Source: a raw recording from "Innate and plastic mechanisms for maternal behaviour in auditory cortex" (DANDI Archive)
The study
Pup-naive virgin female mice are co-housed with a mother and litter and tested for retrieval of isolated pups. The authors image calcium in excitatory or inhibitory neurons of the auditory cortex while playing pure tones, pup distress calls and calls morphed to be faster or slower. They ask how much of the sensitivity to pup calls is innate and how experience and oxytocin shape it.

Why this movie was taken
It is one of many recordings made to compare sound responses across stages of co-housing. Mouse NV32 (C57BL/6) was tested for retrieval every 12 h; this session is 24 h after her first retrieval. Pure tones in half-octave steps were played; their times are not stored. One grey panel shows in vivo two-photon imaging of a calcium indicator (type not recorded) in excitatory neurons; a cell brightens as calcium rises with firing. The clip is a 58.62 s excerpt (raw frames 708-941 of 1450, 3.9 frames per s), shown as a running mean of 5 frames (1.3 s) with slight smoothing, so brief events are blurred in time. Contrast is fixed; fine flickering grain is photon noise. Motion and bleaching are not corrected, so shifts of the picture or of focus can mimic brightness changes. Scale unknown; the picture may be rotated or mirrored. The excerpt was not chosen for its content and may be uneventful.

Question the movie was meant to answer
Do excitatory neurons in this field change in brightness while tones are played, and if so which cells, when and for how long?

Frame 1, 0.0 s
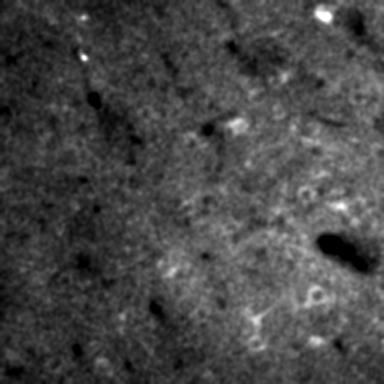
The excitatory neurons of this mouse's auditory cortex sit in a dense felt of their own dendrites and axons, threaded by blood vessels. When a tone drives a neuron to fire, calcium enters through voltage-gated channels and the indicator brightens; in other cortical recordings the rise is fast and the decay takes a second or so as pumps clear calcium. Each cell normally prefers certain frequencies, so half-octave tones should recruit different, sparse subsets, against spontaneous firing. This female began retrieving pups a day ago, and comparing sessions asks whether that experience retunes the cells.

At this moment most neurons look quiet, their somata barely standing out from the neuropil. A few form clear rings, notably two below the large vessel, because the indicator fills cytoplasm but spares the nucleus; near one of them a brighter node sends out thin branches, probably dendrite. Blood excludes the indicator, so vessels are dark, the largest cut obliquely. The neuropil is brighter around that vessel than on the far side, which may reflect uneven expression or depth. Several compact spots are much brighter, including one near-saturated body; these could be active cells, overfilled cells or autofluorescent debris. One averaged frame cannot separate firing from high expression; only change over time can.

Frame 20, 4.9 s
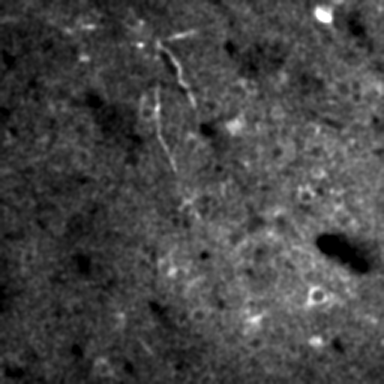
At least one neuron has probably just fired strongly, with calcium filling long stretches of its processes. Until about 4 s these were indistinguishable from the neuropil, apart from one faint segment at 4.1 s; by 4.9 s two long, thin processes and a shorter branch stand out, one following a small vessel. They reach half their rise within about a quarter of a second of each other, as expected if action potentials invade a dendritic tree, although averaging would hide any spread. Their parent soma is not identifiable. The faint ring-shaped cell beside one process may only be a neighbour, and whether the segments belong to one cell is unclear.

Focus movement is the alternative, but it is weak here. The lower ring below the large vessel disappears by 0.8 s, so the plane is settling in the first second; after that the surrounding somata and vessels hold their form while the processes appear. The small bright spots near the same region vanish and return within seconds against this steady background, so some may be dendrites cut across and briefly active. A fade over a second or so with stable neighbours would strengthen firing. The neuropil shows no general rise, and without tone times this cannot be called a sound response.

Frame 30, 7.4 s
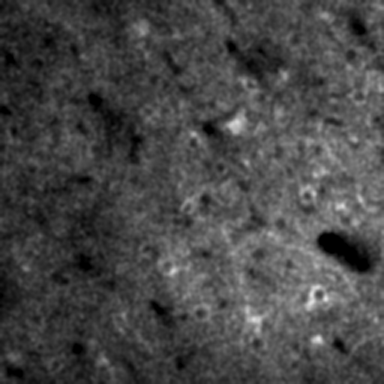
The neuron or neurons whose processes lit up are probably returning to rest, as pumps clear calcium. The long processes peak between 5.1 and 5.6 s, are half faded by about 6.1–6.4 s and are lost by 7.4 s, the lower one slightly before the upper. Through the first part of this fade the ring below the large vessel, the pale soma beside a small vessel and the vessels largely keep their form, so a brief firing event explains the rise and fall better than dendrites leaving the plane. The near-saturated body far from them falls to half by about 5.6 s, which could be the end of activity in another cell, though it lies at the field's edge, where movement counts most. Around 6 s a few small spots beside the large vessel also brighten weakly and fade.

Some slow drift joins in from about 6 s: ring-shaped somata emerge near small vessels, some capillary profiles sharpen, and the pale soma becomes more triangular, like a pyramidal cell cut at a slightly different depth. The bright ring below the large vessel persists, suggesting high resting indicator signal rather than a transient. No tone response is demonstrated.

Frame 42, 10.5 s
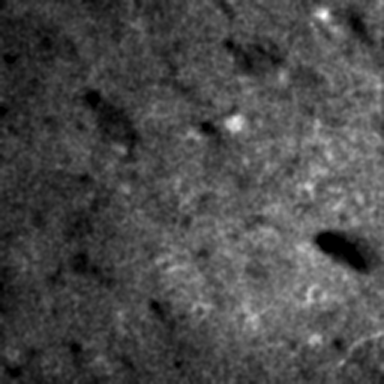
The neurons are again being sliced at a different depth, and this accounts for most of the change better than firing does. From about 9 s the ring-shaped soma above the large vessel loses its dark nuclear centre, and by 10.5 s only a small bright patch remains, as if the plane has slid from mid-nucleus to the cytoplasm near the cell's edge. Falling calcium should dim a ring without closing its centre. The ring below the large vessel fades alongside it, the triangular soma rounds up, and small vessels blur or change outline, most strongly from about 10 s.

The near-saturated body re-emerges from 8.4 s and peaks around 9.5–10 s, starting before the strongest movement, so either renewed firing or a change of depth could return it. A curved process, probably a dendrite or axon, becomes clear by 8.4 s and stays lit beyond 2 s, which suits entry into the plane, though sustained activity is not excluded. The lower ring's persistence, which I took as high resting signal, may simply mean the plane still cut that cell. No tone response is demonstrated.

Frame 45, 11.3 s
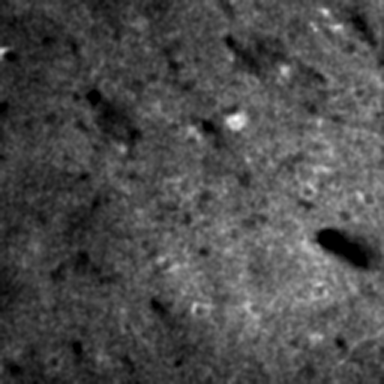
The neurons have probably been carried further from their earlier plane and have now paused at a new depth, rather than sliding back. The soma above the large vessel is a bright patch at 10.5 s, but a dark nuclear centre reopens by 11.0 s and is a small clear ring at 11.3 s. A calcium rise could brighten the cytoplasm, but would not by itself open a nuclear hole. Part of the earlier loss may have been blur, since the 1.3 s averaging mixes depths while tissue moves quickly and sharpens once it rests. Two ring-shaped somata below the large vessel also become better defined, yet the tissue around them resembles the earlier plane less than it did at 10.5 s.

The whole neuropil is about 8% brighter than just before the shift, fairly evenly across the field, which also fits a different depth better than a tone-driven subset of cells. The curved process fades, making sustained activity in it less likely. One compact bright body separates into a few smaller spots, perhaps neighbouring processes at another depth, while the round bright body beside a small vessel persists. A new bright spot emerges next to a vessel at the field's edge, where movement alone could expose it. No tone response can be separated from this movement.

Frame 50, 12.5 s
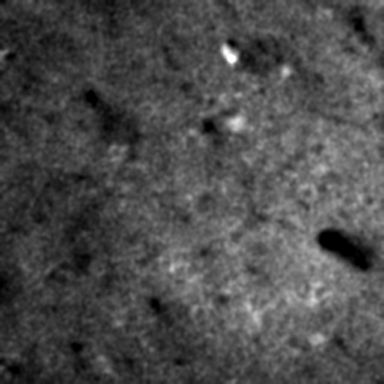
The neurons are probably being cut at yet another depth, although one cell-sized body brightens enough that firing must be considered. It lies against a small vessel, is only a faint spot at 11.3 s, brightens by 11.8 s and is near saturation from 12.0 to 12.5 s. A strong calcium rise could do this, and the averaging would turn even an abrupt onset into a ramp of about a second. But the vessel beside it changes outline as it appears, several capillary profiles fade or vanish, and the curved process and the leftmost ring-shaped soma below the large vessel are lost. Its elongated shape along the vessel would also suit a perivascular, perhaps autofluorescent, cell rather than a neuron.

The round bright body dims gradually while a pale soma becomes broader beside another vessel. These opposite changes fit cells leaving and entering the plane. The neuropil stays 8–10% brighter than before the movement, in all parts of the field, so depth is its likeliest cause and could hide any smaller tone-driven rise. No tone response is demonstrated.

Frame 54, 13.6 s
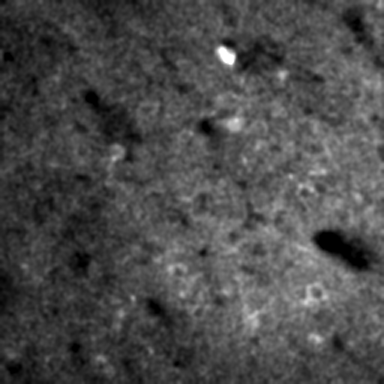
The focal plane has probably slid back toward the middle of several neurons, so their anatomy sharpens without clear evidence of firing. The soma above the large vessel, a faint ring at 12.5 s, gains a crisp rim by 13.1 s. The soma below the vessel resolves from bright patches into a ring by 13.3 s, and another ring forms farther away. Nuclear centres opening in separate cells within about half a second suit movement better than calcium influx. The cell beside the oblique dark vessel also becomes ring-like and shows a short process, perhaps a dendrite, while the bright spot at the field's edge is lost.

The near-saturated body stays bright and broadens to 13.6 s. If the plane matched that at 11.3 s, when this body was faint, its persistence would favour a real calcium rise; but the curved process has not returned, so the match is incomplete. The neuropil shows no general rise, and no tone response is demonstrated.

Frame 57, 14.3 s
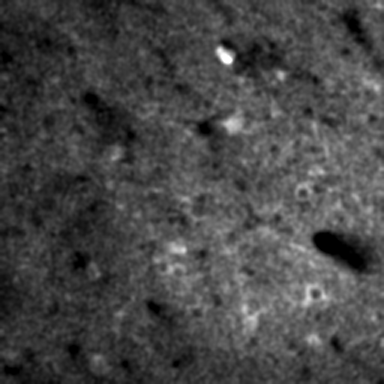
The neurons are still mostly being re-sliced by a slow drift in depth, but one patch brightens in a way that could be firing. It lies beside the pair of small ring-shaped somata far from the large vessel; it is barely distinguishable at 13.6 s, appears by 14.1 s and is clear at 14.3 s, while the ring next to it stays recognisable. A calcium rise in one cell among quiet neighbours would look like this, but so would the edge of a soma entering the plane.

Drift is evident elsewhere: the soma above the large vessel closes into a fuller ring around its nucleus, while the cell beside the oblique vessel loses its ring and short process. A faint triangular soma tapering to a point also emerges, probably a pyramidal cell cut near the base of a dendrite. The near-saturated body narrows slightly but stays bright more than 2 s after appearing, which fits a steadily bright object better than a brief transient. No tone response is demonstrated.

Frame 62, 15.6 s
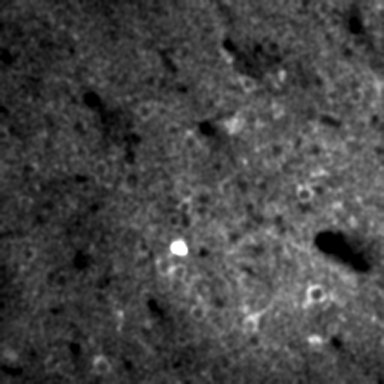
One neuron has probably fired strongly while the tissue settles back to an earlier depth, which strengthens the firing I suggested at 14.3 s. The patch beside the paired small rings reaches half its rise by about 14.5 s, grows into a compact, near-saturated soma-sized body by 15.1 s and holds to 15.6 s. The tissue now looks much as it did in the first seconds of the excerpt, when this body was barely visible, so depth alone should not make it this bright. Calcium influx during a burst would, and saturation could hide its nucleus.

Settling explains the changes elsewhere. Its two neighbours become fuller rings but brighten little, dark-centred somata emerge across the tissue, including one near the vessel cluster by 14.8 s, and the neuropil falls back from its brightness during the movement. The earlier near-saturated body narrows to a faint streak along its vessel, more consistent with a perivascular structure leaving the plane than with a neuron, though a decaying transient is possible. The triangular soma loses its tapering point and two thin processes vanish by 14.8–15.1 s, perhaps because the plane passes from dendrites into somata. No tone response is demonstrated.

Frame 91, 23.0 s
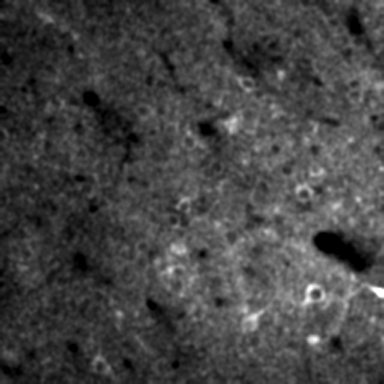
Individual neurons have probably been firing one after another, because bright signals come and go while their neighbours stay in focus. The compact soma beside the paired rings fades from about 17 s, brightens again near 19 s and is a faint patch by 20.5 s, with a smaller rise near 22 s; calcium is being cleared and then topped up by further spiking. A second round soma, beside a small vessel, peaks at 16.9 s and is gone by 18.2 s. From about 17 to 18.7 s several compact spots flanking the large vessel then brighten and fade in step, probably dendrites cut across, perhaps of one neuron. By 23.0 s a near-saturated, tapering structure at the field's edge and thin branches nearby light up, probably a soma or thick dendrite with its arbor, though their continuity is uncertain.

The bright ring below the large vessel, the triangular soma and the vessels hold their form throughout, so depth movement contributes little. The neuropil also brightens by 2–3% for about a second around 18.5 s, and starts to rise again at 23 s. That could be input shared by many fine processes, from a tone or from spontaneous activity; without tone times, neither is established.

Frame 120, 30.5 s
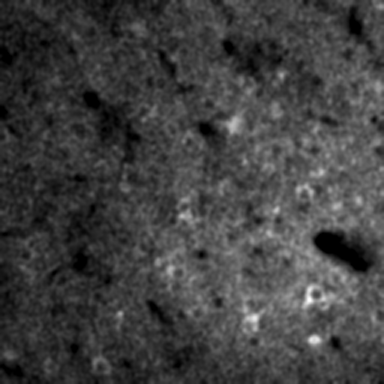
Several processes have probably carried brief, separate calcium events, most likely from different neurons firing at different times. The structure at the field's edge and its forked branches reach near saturation by 24.3 s and are gone by 25.6 s, while the ring below the large vessel, the triangular soma with its dendrite and the vessel itself hold their form. The branch pattern differs between 23.0 and 24.3 s, so different branches may have lit in turn, or a slight depth shift contributes.

Far away, long branched processes light up from about 24.5 s, peak near 25.3 s and fade by 26.6 s, then brighten again more weakly from about 28 s and are lost by 30 s. Their course matches the processes at 4.9 s, so the same neuron or neurons probably fired again, twice. The compact spots flanking the large vessel, in the same places as at 18 s, rise together near 27 s, between these two events, and fade by 30.5 s, so they probably belong to a different neuron. From about 29 s a patch brightens beside a small distant ring and partly covers a dark nucleus next to it, which could be sustained firing or a local shift in depth. Most somata show no clear transient. Two slight, second-long rises of the neuropil, near 23.7 and 28.8 s, follow the one at 18.5 s by about 5 s each; a regular sound could do this, but a tone link remains unproven.

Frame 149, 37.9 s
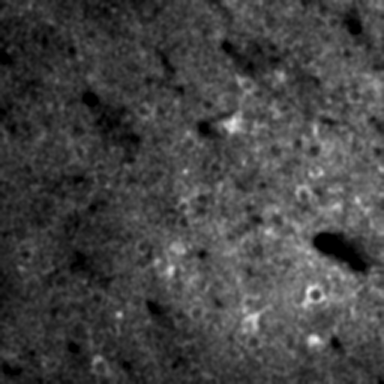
Most excitatory neurons are probably near their resting calcium level over these seven seconds, while a few fire briefly and weakly. Near 33.7 s a patch beside small vessels above the large one brightens and is half faded by about 34.3 s. At about 34.3 s the soma beside the paired rings, the cell that was bright at 15 s, brightens modestly and fades within a second or two. Vessels and the ring below the large vessel hold their form, so both are reasonable candidates for firing.

The bright patch beside another small ring lasts about 4.5 s, to 33.0 s, and is lost by 34.3 s, uncovering a dark nucleus that was also visible before the patch appeared. Sustained firing in an overlying soma or a small local shift in depth could each do this. The ring above the large vessel closes by 33.0 s, then partly opens by 37.9 s, so slight drift continues; the ring below it and the star-shaped cell beside a small vessel persist, more like stable indicator signal than transients.

Two processes are weaker candidates: one at the field's edge appears at 31.7 s and is gone by 33.0 s, and another stands out near the large vessel at 34.3–35.3 s, then fades. Both could be dendritic calcium or oblique dendrites crossing the plane. No tone response is demonstrated.

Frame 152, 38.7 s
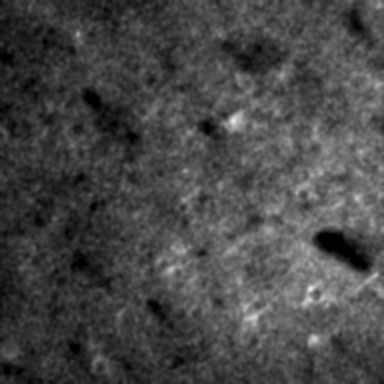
The tissue has probably moved abruptly in depth, carrying many excitatory neurons off the mid-nuclear plane at once, with no clear sign of new firing. Several dark nuclei above the large vessel fill in between 38.1 and 38.7 s, the ring-shaped soma there loses its rim, and the ring below the vessel breaks into patches around a smaller dark centre. Small vessels blur, fade or lengthen over the same half-second, which calcium cannot cause. The 1.3 s averaging probably mixes the old and new planes, so the true shift may be faster than this gradual fade.

A thin, straight process beside the lower end of the large vessel strengthens from a trace at 37.9 s to a clear line by 38.7 s. Far from it, a compact spot gives way to a faint curved process, as if a dendrite or axon were now cut lengthwise. Calcium could brighten the straight process, but its timing favours re-slicing. No tone response is demonstrated.

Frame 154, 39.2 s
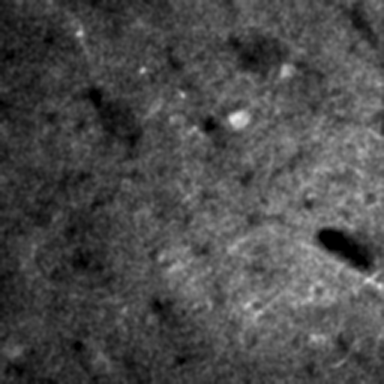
The excitatory neurons are probably still being carried through the focal plane, now leaving many mid-soma cuts for shallower or deeper slices of cells and processes. The soma above the large vessel loses its remaining rim, the ring below it fades to a faint outline, and the triangular soma dims, while a round patch emerges beside the wide upper vessel and two tiny spots, perhaps dendrites cut across, appear nearby. Vessel profiles change with them, so a general fall in calcium is a poor explanation.

The star-shaped cell beside a small vessel becomes a smooth, brighter, rounded body without a visible nucleus. Firing could raise its signal, but the new outline suggests another level of that soma or a different cell. Beside the large vessel, the single straight process gives way by 38.9 s to crossing segments, as if another process had entered the plane; this supports re-slicing over a calcium rise in one dendrite. No tone response is demonstrated.

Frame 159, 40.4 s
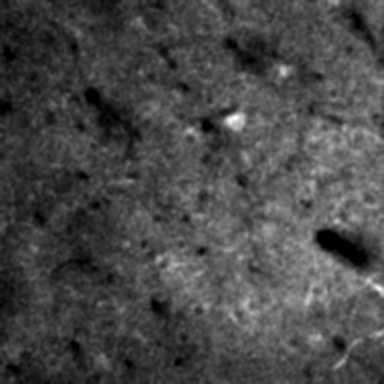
The excitatory neurons are probably still drifting through the focal plane, more slowly than at 38–39 s, so new stretches of process are exposed while others leave. A sinuous process, probably a dendrite or axon, is a short segment beside a small vessel at 39.2 s, reaches the field's edge by 39.7 s and stays lit to 40.4 s. An action potential would invade that length within milliseconds, so this stepwise appearance favours an oblique process tilting into the plane, although averaging blurs onset and a calcium rise could add brightness.

Other processes support drift: the crossing segments beside the large vessel merge into one thick line, the faint arc near it fades by 40.2 s, and the tiny spots farther away are lost by 40.4 s. Meanwhile a curved capillary emerges elsewhere, which calcium cannot explain. The bright rounded body regains an angular outline without dimming, making a different cell, as I suggested at 39.2 s, less likely. No tone response is demonstrated.

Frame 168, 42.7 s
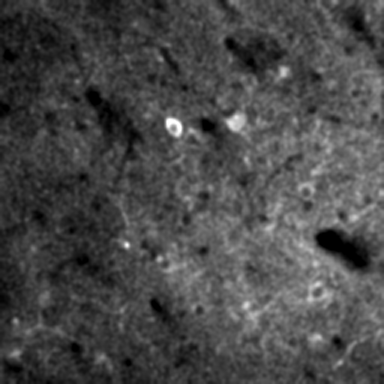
One excitatory neuron has probably just fired strongly, although the tissue is still moving. Its soma, beside a small vessel and across it from the bright rounded body, is indistinguishable from neuropil at 42.0 s, a crisp ring by 42.5 s and near saturation by 42.7 s. Calcium filling the cytoplasm around an indicator-poor nucleus would give this shape, and averaging would stretch an abrupt onset into such a ramp. The faint partial ring next to it and the rounded body barely change over that half-second, and no comparable soma was seen there earlier at any depth.

Depth movement still contributes: by 42.0 s the ring below the large vessel sharpens, another opens above it and a thin capillary emerges, while the line beside that vessel is lost. The plane keeps sliding while the soma brightens, so a bright cell entering it is not excluded; decay with stable neighbours would help decide. A distant curved process appears at 41.5 s and fades by 42.7 s, ambiguous between calcium and re-slicing. Without tone times, the response could be spontaneous.

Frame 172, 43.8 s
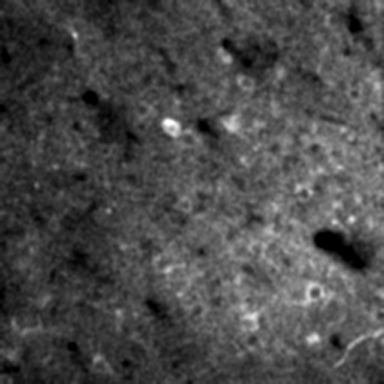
The neuron that probably fired at 42.7 s stays bright, but the tissue is moving again, so the clean decay I hoped for cannot be read. Its soma is near saturation through 43.5 s while the nuclear centre fills in, then dims by 43.8 s, with brightness heaviest on one side. Falling calcium may contribute to the dimming, but the closing nucleus suggests the plane is also leaving mid-soma. The partial ring beside it persists faintly, so firing remains plausible but unconfirmed.

The movement is evident elsewhere: an oblique capillary fades by 43.3 s, another soma ring appears near the wide upper vessel by 43.5 s, and the ring below the large vessel closes around a crisp nucleus. The rounded body blurs and dims over the same interval.

A process at the field's edge, faint at 42.7 s, brightens along its length to a clear line by 43.8 s. This could be dendritic calcium or a dendrite or axon coming into focus. No tone response is demonstrated.

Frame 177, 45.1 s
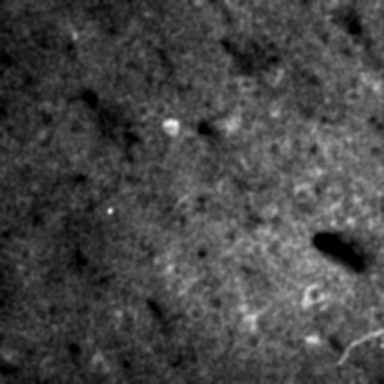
A pyramidal-looking neuron near the large vessel has probably been exposed briefly by tissue movement, though a short calcium event is possible. Its soma is barely traceable at 43.8 s, forms a ring by 44.0 s, and by 44.5 s carries a long process, probably a dendrite, running toward the ring below the vessel. Both fade at 44.8 s and are almost lost by 45.1 s. This short, nearly symmetric rise and fall, about 1.3 s wide, is about what averaging would make of a very brief exposure; calcium clearance should leave a longer tail. The soma above the large vessel also closes into a fuller ring and then loses its rim on much the same schedule, and a nearby capillary fades, supporting re-slicing.

The soma that probably fired at 42.7 s dims modestly but remains bright more than 2 s later, suggesting repeated spiking or simply high indicator signal. The process at the field's edge also persists, making a single brief transient less likely. No tone response is demonstrated.

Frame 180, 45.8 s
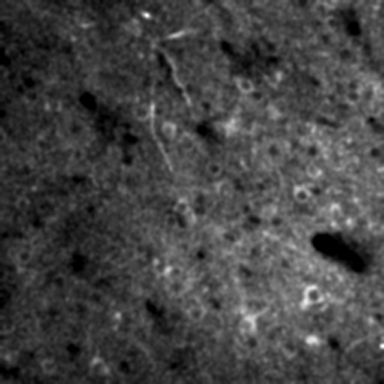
The excitatory neurons have probably been carried back toward mid-soma depth, and one or more of them now fires into a set of long processes. Over about half a second the soma above the large vessel regains a crisp nuclear hole, dark-centred cells emerge in several places, and the process at the field's edge and an isolated bright spot fade.

Two long thin processes, one running beside a small vessel, and a shorter branch are traces at 45.6 s and clear by 45.8 s. Their course matches that at 4.9 s and 25.3 s. In the quiet stretches at this depth, such as 15–22 s, they were not visible, so merely returning to the plane should not reveal them; another calcium event in the same neuron or neurons is the better explanation, although the shift ends so close to their onset that some contribution from focus remains possible.

The soma that probably fired at 42.7 s falls to a dim ring. Its nucleus is in view again, as at 42.5 s, so its lower brightness gives some support to calcium clearance, but depth may still differ. No tone response is demonstrated.

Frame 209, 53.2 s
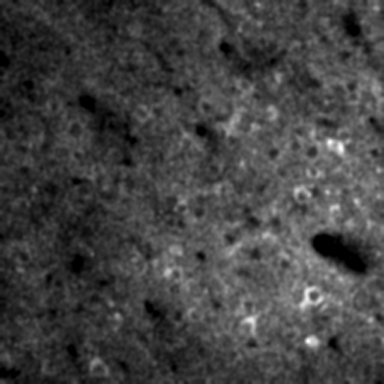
At least one excitatory neuron has probably fired strongly, giving the clearest rise and decay so far. A compact soma-sized body far from the large vessel emerges at 49.7 s, nears saturation by 50.7 s, begins to shrink by 52.0 s and is a faint patch at 53.2 s. It lies exactly where the soma beside the paired rings was bright at 15 s, so the same neuron has probably fired again. The small vessel beside it and the ring below the large vessel hold their form. That fits calcium entry and clearance, possibly prolonged by repeated spiking. The patch near small vessels above the large one, active before at 33.7 s, brightens from about 50 s and again, more strongly, to 52.7 s.

The long processes peak near 46.8 s and are lost by 48.4 s. The spots flanking the large vessel rise together from 47 s, while the processes are still lit, and fade by about 49.3 s. In other cortex, branches of one dendritic tree show widespread, highly correlated calcium transients (PMC6974354), so each set may be one neuron's arbor. Both sets were also active about 20–21 s earlier, which a repeated tone sequence could produce, but the spots were active at 18 s without the processes, so a fixed sequence is doubtful. Slight drift near 52–53 s changes a few faint rings. Without tone times, a sound response is unproven.

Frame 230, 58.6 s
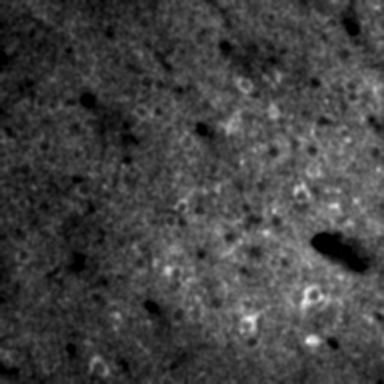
Separate excitatory neurons or their branches have probably fired in turn, giving some of this excerpt's best-supported activity. By 54.3 s the patch near small vessels above the large vessel is gone, while several compact spots around the large vessel are near saturation; all but one are faint or lost by 55.8 s. The vessel and the ring below it hold their form, so these are probably dendrites cut across, perhaps branches of one neuron since they light together.

The soma beside the paired rings, only a faint patch at 53.2 s, then brightens from about 55.6 s, peaks near 56.2 s and is nearly back to faint by 57.9–58.6 s while those neighbours persist. It is in the same place as the body that was bright at 15 s and at 51 s, so one neuron has probably fired a third strong time, more weakly and for barely two seconds. A few faint cells change slightly in outline, so slight drift continues.

The spots occupy the places lit near 18, 28 and 48 s. Gaps of about 10, 20 and 6 s do not fit one fixed repeat, although a neuron could respond to some tones and not to others. Activity looks sparse and lasts a second or two, but tone-driven and spontaneous firing remain inseparable.

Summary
Excitatory neurons fire when summed input reaches threshold. Calcium then enters the soma and dendrites, the indicator brightens, and clearance dims it over a second or so. Here most somata stayed near a steady brightness while a few cells and processes brightened strongly, several of them repeatedly. One soma beside a pair of small rings was bright from about 14.5 to 18 s with a second rise near 19 s, and again at 50–52.5 s and 56.2 s. A set of long processes lit at about 5, 25, 28.5 and 47 s. A group of spots flanking the large vessel, rising together, lit at 18, 28, 48 and 54.4 s. Single clear events came from a soma at 16.9 s and a structure with branches at the field's edge at 23–25 s. A patch above the large vessel was active at 33.7 and 50–53 s. A ring-shaped soma near saturation at 42.7 s was dim by 45.8 s, but depth shifts overlapped its rise and decay.

Tissue movement dominated about 10–14.5 s and 38.3–45.5 s, when nuclei opened and closed, small vessels changed outline and the whole neuropil brightened by roughly 8–10%. Outside these episodes the plane was fairly steady and the neuropil changed by only a few per cent. Activity therefore looks sparse, staggered and recurrent in the same few neurons.

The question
The movie answers this partly. Some excitatory cells probably changed brightness through firing, for roughly one to four seconds, although averaging lengthens brief events. The best evidence is the soma that brightened three times and the processes and spots that returned four times each in the same places while neighbours and vessels held their form. The soma at 42.7 s is a less clean candidate, because the plane was moving. The near-saturated body at 12–15 s and the curved process at the field's edge are ambiguous or better explained by depth. Without tone times, no event can be called a sound response, and frequency preference or effects of maternal experience cannot be judged.

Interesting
1. The processes and the spots recur at uneven intervals, about 20, 3 and 18 s for one and 10, 20 and 6 s for the other. They may be two neurons answering different subsets of the tones, or spontaneous firing; repeats of the same sound are known to recruit different auditory cortical ensembles (PMC12685297), so a preferred tone need not evoke a response each time. I am fairly sure these are the same structures. Aligning the events to the tone log would test this.

2. Between 18 and 29 s the neuropil brightened by 2–3% three times, about 5 s apart, while the tissue held still. A regular tone could do this through input shared by many processes, but three small rises are few and the rhythm is not clear later. The tone log would settle it.

3. Depth shifts clustered in two episodes. In awake mice, motor behaviour can shift the plane by several microns (PMC7318612), and locomotion on average suppresses auditory cortical activity (PMC10499203). The movement is fairly certain, its cause a guess. Video of the animal with pupil and running records would show whether activity changes with state.

4. Many round dark profiles, some rimmed, dot the neuropil at 58.6 s. Some are probably nuclei of dim neurons; others could be non-expressing cells or capillaries cut across. Confidence is moderate for the rimmed ones. A depth stack with nuclear, inhibitory-cell and plasma labels would show what fraction of cells this recording can report on.

